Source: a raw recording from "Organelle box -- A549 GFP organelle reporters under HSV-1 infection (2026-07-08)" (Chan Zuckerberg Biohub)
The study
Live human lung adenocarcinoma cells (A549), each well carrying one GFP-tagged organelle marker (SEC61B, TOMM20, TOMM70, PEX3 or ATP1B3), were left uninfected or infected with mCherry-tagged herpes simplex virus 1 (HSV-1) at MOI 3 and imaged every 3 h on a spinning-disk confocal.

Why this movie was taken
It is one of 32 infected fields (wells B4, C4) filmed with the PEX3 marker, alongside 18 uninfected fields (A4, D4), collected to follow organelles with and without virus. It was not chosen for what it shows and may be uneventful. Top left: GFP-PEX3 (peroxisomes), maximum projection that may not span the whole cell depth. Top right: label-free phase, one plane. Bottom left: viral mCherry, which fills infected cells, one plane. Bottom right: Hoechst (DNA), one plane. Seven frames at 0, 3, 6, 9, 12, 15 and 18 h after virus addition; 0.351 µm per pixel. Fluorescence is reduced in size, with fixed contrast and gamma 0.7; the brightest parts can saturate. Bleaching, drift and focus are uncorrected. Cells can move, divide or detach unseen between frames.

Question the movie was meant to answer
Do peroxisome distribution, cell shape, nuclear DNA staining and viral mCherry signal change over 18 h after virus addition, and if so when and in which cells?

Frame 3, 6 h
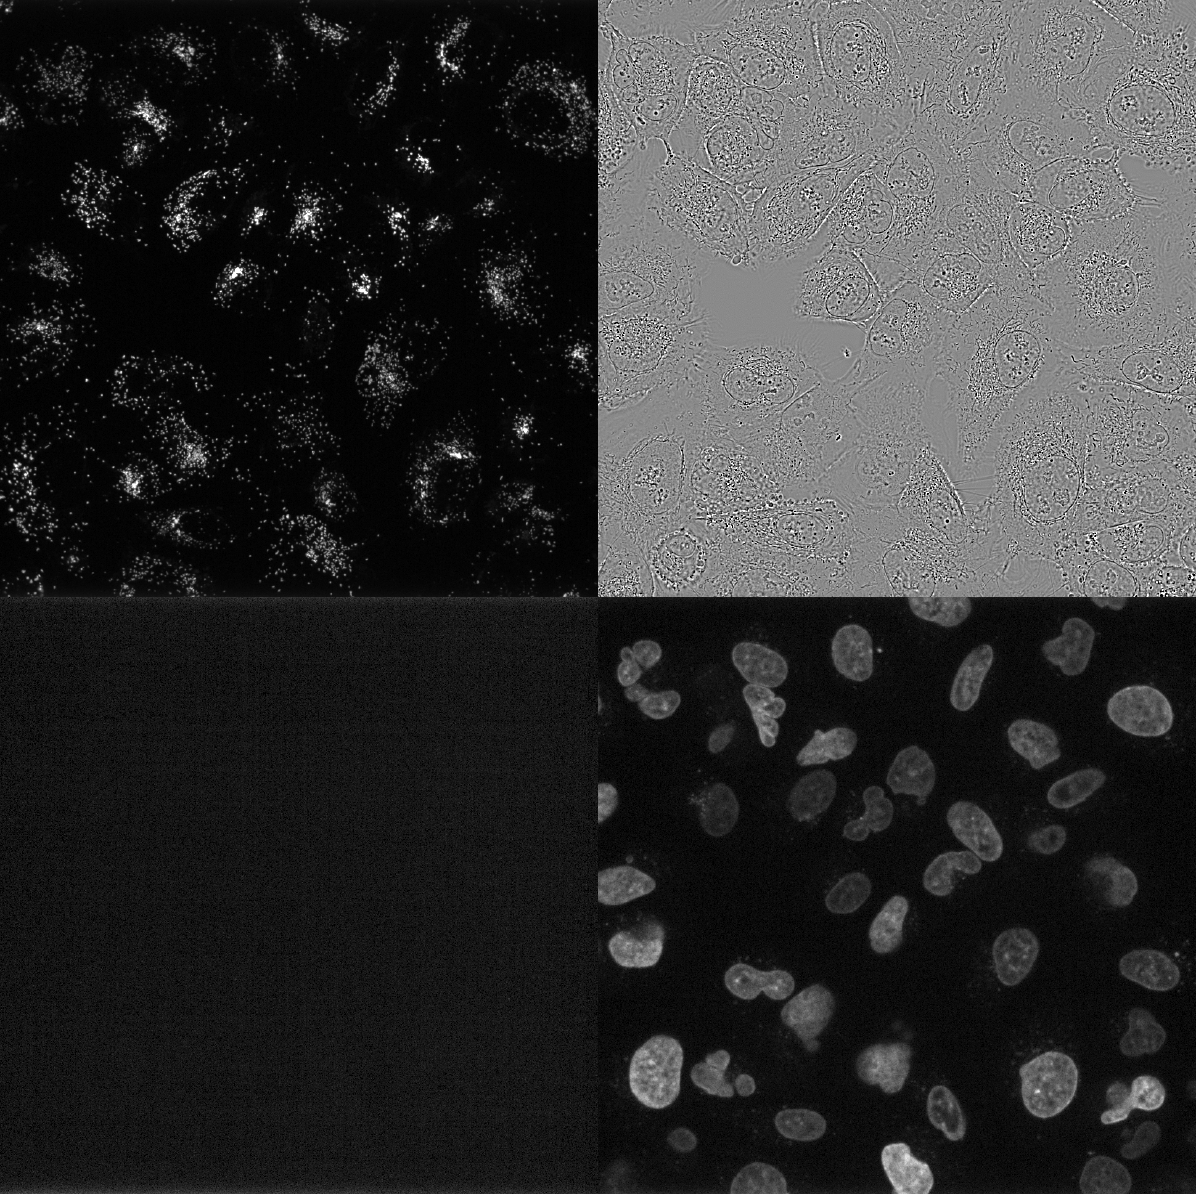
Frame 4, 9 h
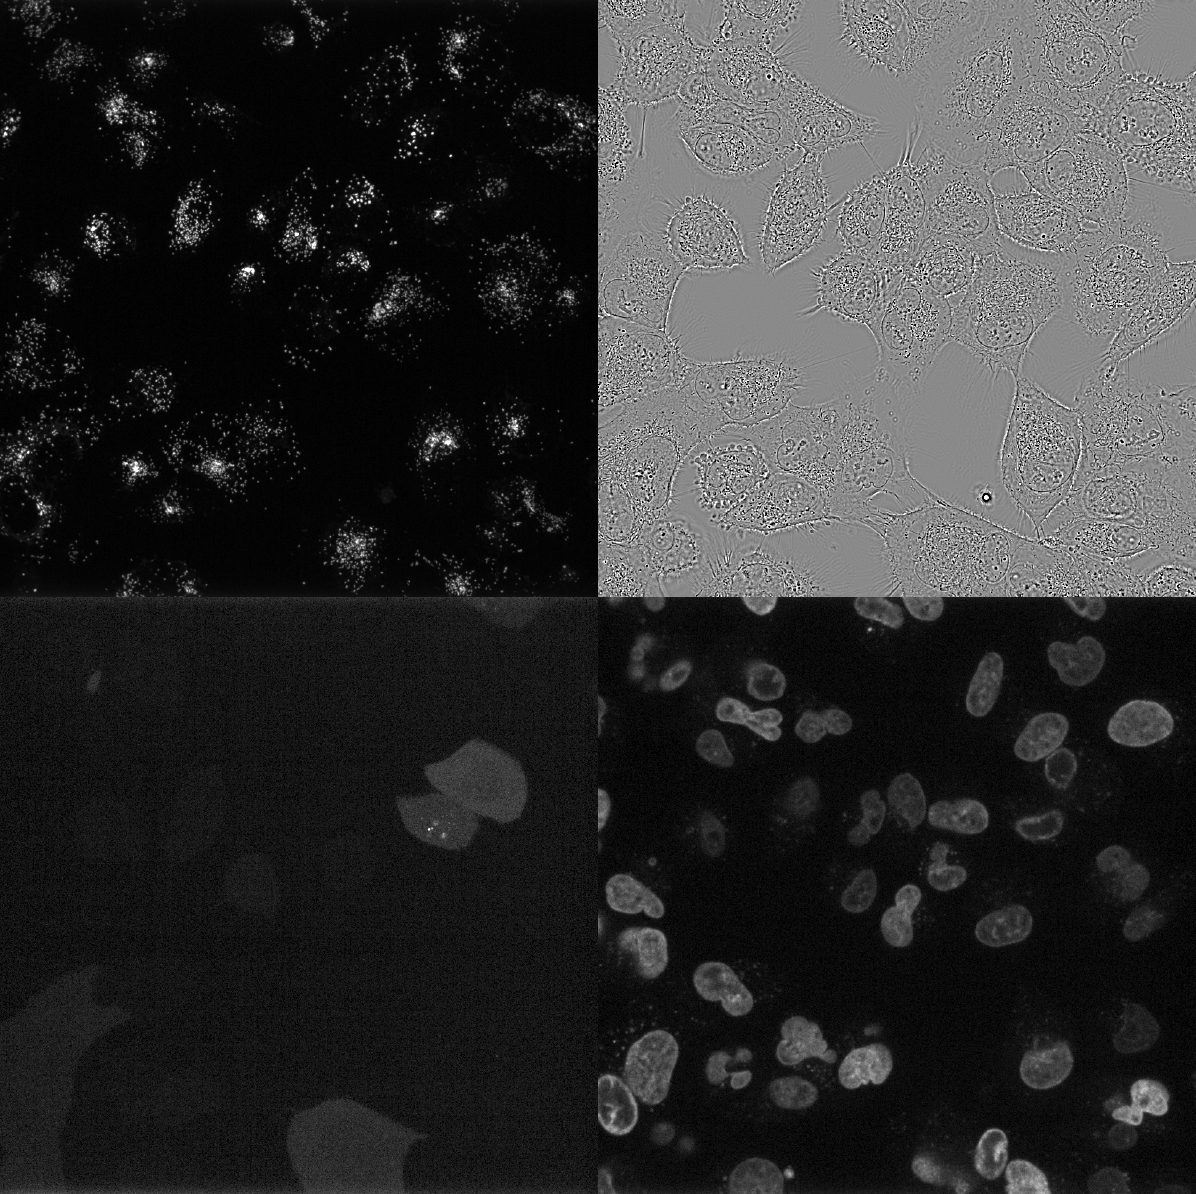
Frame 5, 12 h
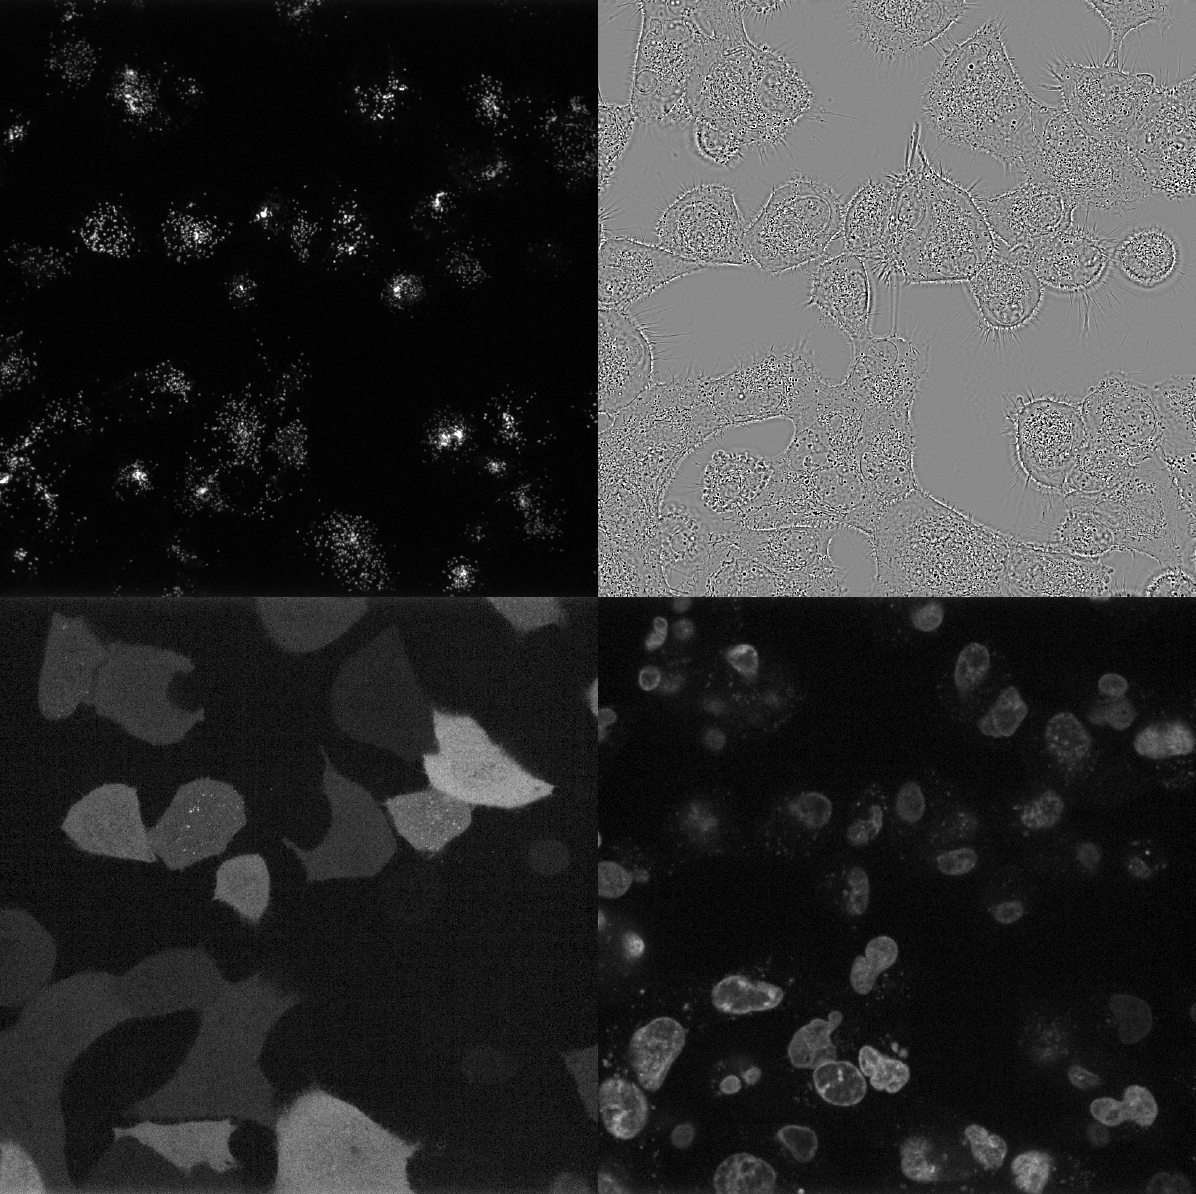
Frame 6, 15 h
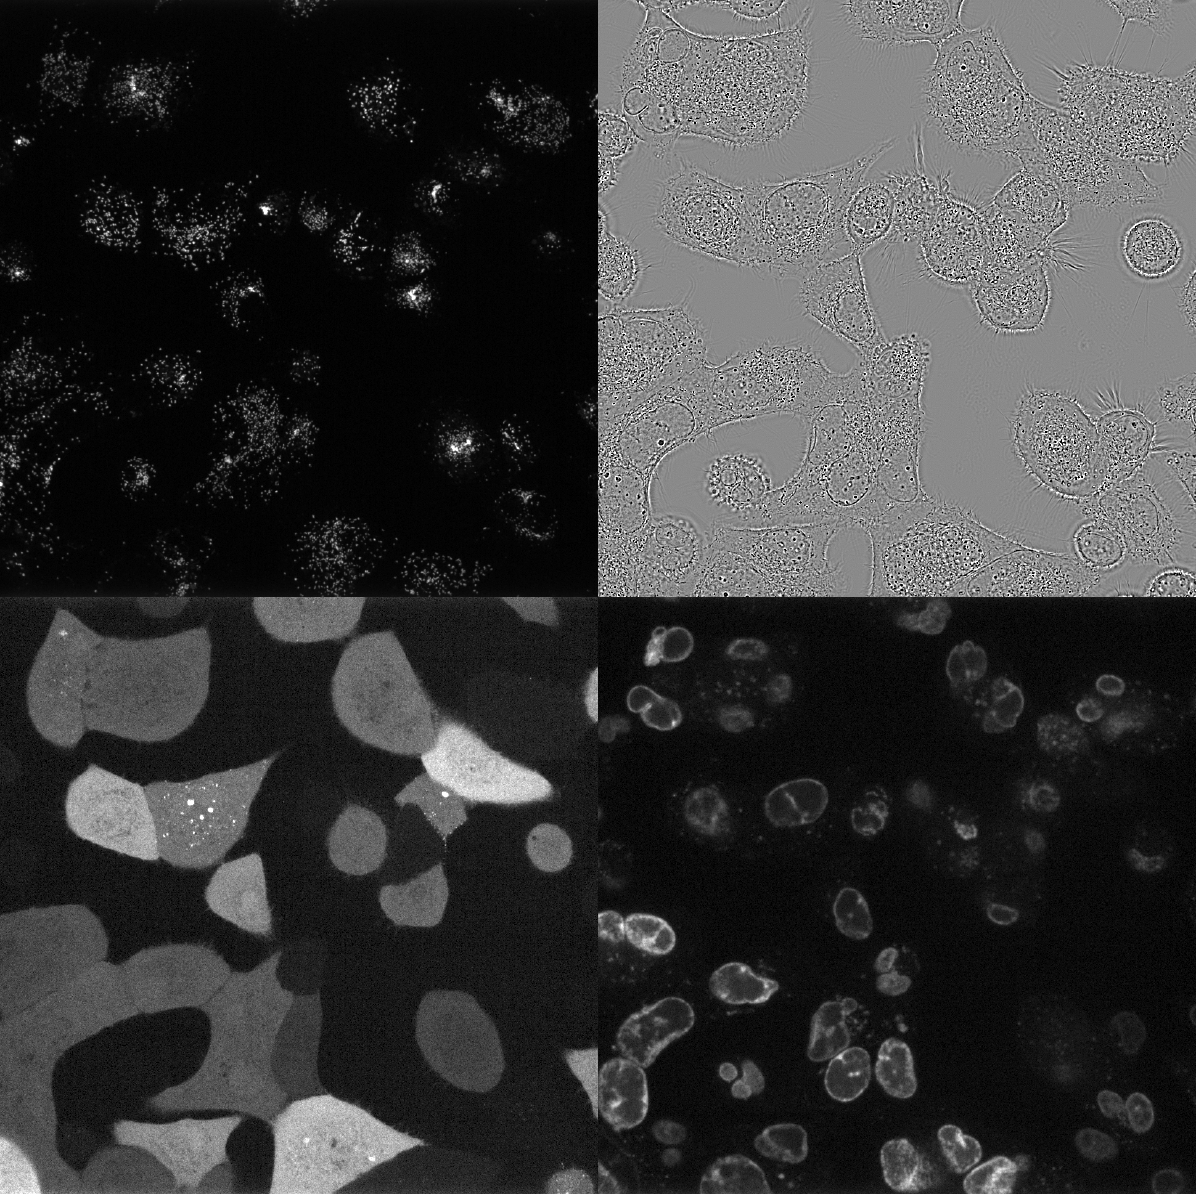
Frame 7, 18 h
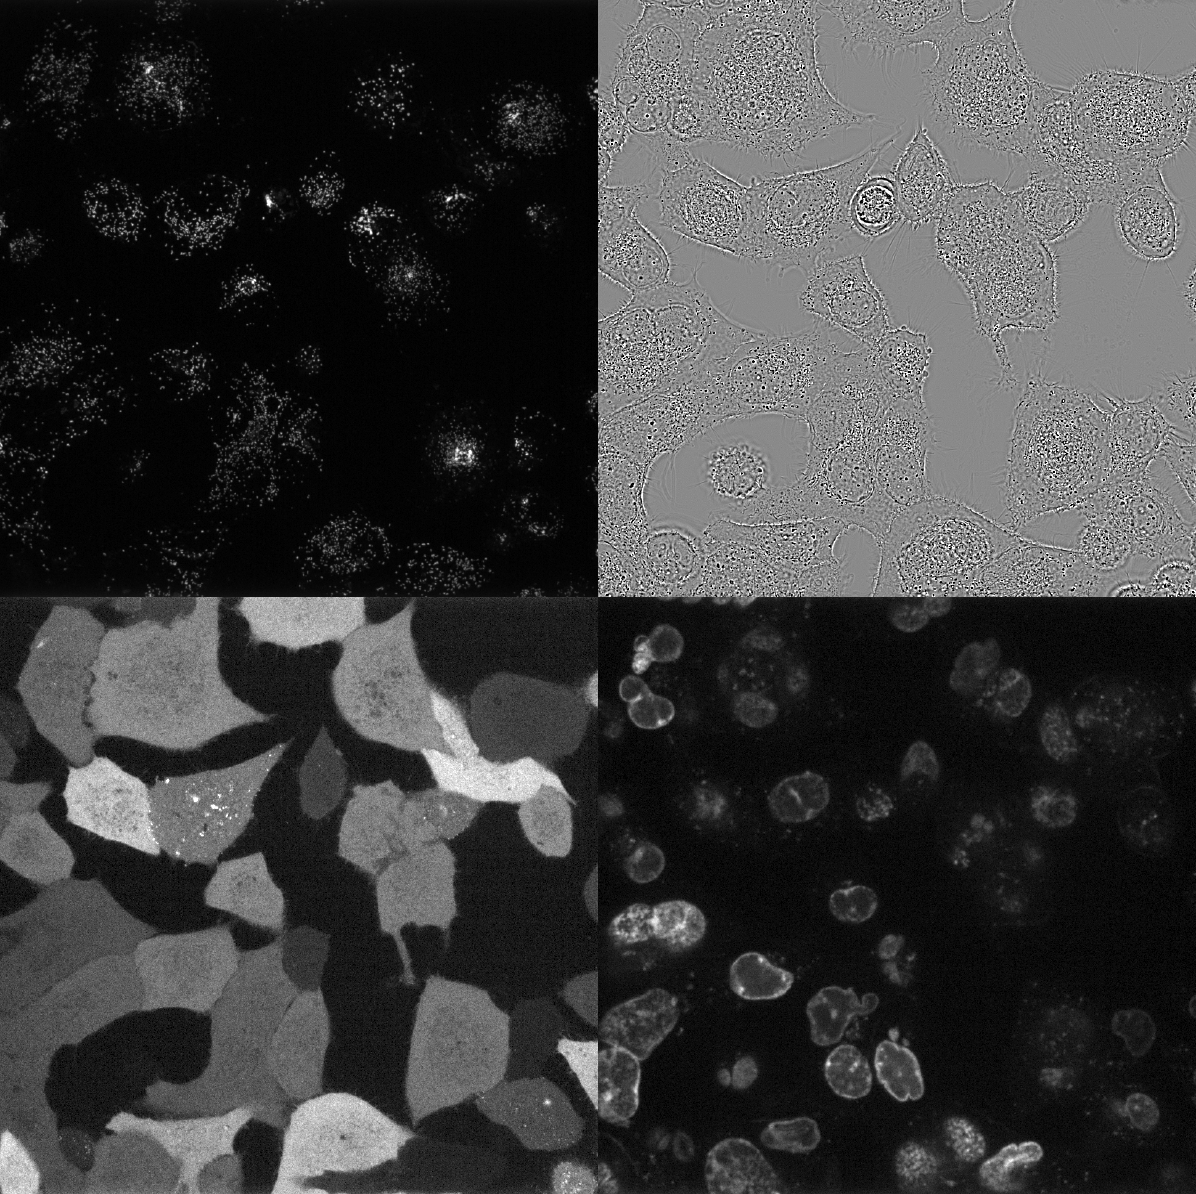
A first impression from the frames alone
Reporter foci form in one cell of a touching pair while the partner stays smooth, and the punctate cell's diffuse mCherry lags. Seen: at least three adjacent pairs contain one punctate and one smooth cell. In the left-centre pair the two look similar at 12 h, when the foci are fine. By 15 to 18 h one cell has large bright foci and only moderate diffuse signal, while its smooth partner is much brighter. In the first pair the punctate cell is also the dimmer one. Inference: foci may sequester the reporter, or mark a cell with slower or defective viral expression, rather than simply appearing at high expression. Because mCherry resists lysosomal breakdown, foci could also be autolysosomes or engulfed debris. The brightness comparison is by eye, from one plane.

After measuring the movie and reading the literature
Viral reporter forms dots in some infected cells
In herpes-infected lung cells the red viral reporter gathers into bright dots in some cells but not in touching neighbours, and in the few cells that could be counted no reliable link between dots and dimness was found.

The decisive tests are missing. No lysosome or LC3 marker, bafilomycin treatment or mCherry z-stack is available, so what the dots are is not shown. The test of whether dotted cells are dimmer could be run, and it did not reach significance.

What is seen: as infected A549 cells fill with viral mCherry from about 9 h, the signal in some of them gathers into bright dots. In the left-centre pair the same absolute cutoff finds 3, 11 and 17 foci in one cell at 12, 15 and 18 h and none in its partner. Foci transplanted into the bright partner were mostly recovered. Dotted and smooth infected cells occur side by side in 4 of 4 infected fields; 0 of 2 control fields has foci.

Could the data handling produce this? mCherry is one unaveraged plane, so projection cannot create the dots, but dots outside the plane would be missed. Both nuclei of the left pair are sharp at 15 h, though the smooth cell's is blurred at 12 and 18 h. Fixed contrast clips about 53 pixels, underestimating the foci.

The dimness is real in two of the three named pairs. In the left pair the dotted cell is already at 0.69 of its partner at 12 h and 0.50 at 18 h, so they were not alike at 12 h. The upper-left pair is unclear.

As a general rule the dimness is not established. By hand, 10 of 15 dotted cells are dimmer than their smooth neighbours (p=0.30), and two are nearly three times brighter. Automated regions, 9 of 124 dotted, show no difference (p=0.74), with a weak positive correlation at 15 h. Small numbers leave a modest effect possible. The reader was right that dots do not simply mark high expression: dotted cells span 0.03-0.52 in diffuse level.

Sequestration is unlikely: foci hold at most about 7% of in-plane signal against a twofold gap. In the left pair the dotted cell is 1.9 times larger and level times area is nearly equal at 18 h, though not at 15 h (2120 against 3240); dilution in a larger cell is an inference, since thickness is unknown.

The likeliest identity is lysosomal or autophagic accumulation. The nearest paper, PMC13399571, shows mCherry puncta with LC3, and resistance to lysosomal breakdown is known. A B4_2 cell with dots and almost no diffuse signal keeps uptake open, and the unnamed mCherry construct keeps viral structures open. All that is left as new is this appearance in HSV-1-infected A549 cells.

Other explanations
Identity of the foci
1. Engulfed debris or material from neighbours, about 20%. For: the B4_2 cell above. Against: foci are not enriched near the bright neighbour in 4 of 4 cell-frames (p 0.71-1.00). Foci near any cell edge were borderline in one of four (B4_2, p 0.051).
2. Virus particles, assembly compartments or aggregates of a tagged protein, about 18%. The record does not name the mCherry construct, so this cannot be excluded.
3. Artefact (noise, autofluorescence, bleed-through, focus), about 7%. Against: controls and transplant test. Not excluded: foci outside the plane in smooth cells.

Meaning of the foci
4. Sequestration dims the cell, about 3%. Against: at most ~7% of in-plane signal is in foci while the partner's diffuse level is twice as high. Clipping and a single plane leave some room.
5. Foci mark slower or defective expression, about 12%. For: two clear pairs and a lean of 10 of 15; 14 of 20 in automated pairs, which reuse cells and include a debris region. Against: p=0.30; equal medians at 18 h; a weak positive correlation at 15 h; two B4_2 punctate cells are 2.8-2.9 times brighter than their neighbours; and area x level nearly equal in the left pair at 18 h.

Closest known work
Nearest: PMC13399571 (opened at passages): plain mCherry in HeLa and HepG2 cells forms puncta colocalising with LC3B and DAPGreen. Same: cytosolic mCherry becoming punctate. Left as new: only that a virus-borne mCherry does something similar-looking in some HSV-1-infected A549 cells; the identity of the foci is unproved here.
- PMC9385206 (opened at passages): RFP resists lysosomal proteolysis and accumulates in lysosomes under basal conditions. No infection.
- PMC3931630 (opened at passages): mCherry persists in lysosomes. No infection.
- PMC6570482 (opened at passages): timing, rate and level of HSV-1 gene expression vary between single cells. No reporter foci.
- PMC10374626 (opened at passages): HSV-1 gene expression does not scale with cell size, which fits dilution in larger cells. No foci.
- PMC7948757 (opened at passages): dual-reporter HSV-1; lysosomes and endosomes gather near gC-rich compartments. Tagged viral proteins, not a filling reporter.

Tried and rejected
- Foci as the missing signal: too little, at most ~7% in plane.
- Punctate cells dimmer as a rule: 10 of 15, p=0.30; 9 of 124 automated regions, p=0.74. Both have low power.
- Contact with the bright neighbour: no enrichment.
- Match to PEX3 or Hoechst granules: none; PEX3 is a projection, so weak.
- Limits: the hand census was chosen by eye; one of its cells (B4_0, P3) has no foci inside the counting disc, and a few neighbours may be close rather than touching (for example C4_2, P2). Automated segmentation merges or splits some cells and misses edge cells. Fields in one well are not independent.

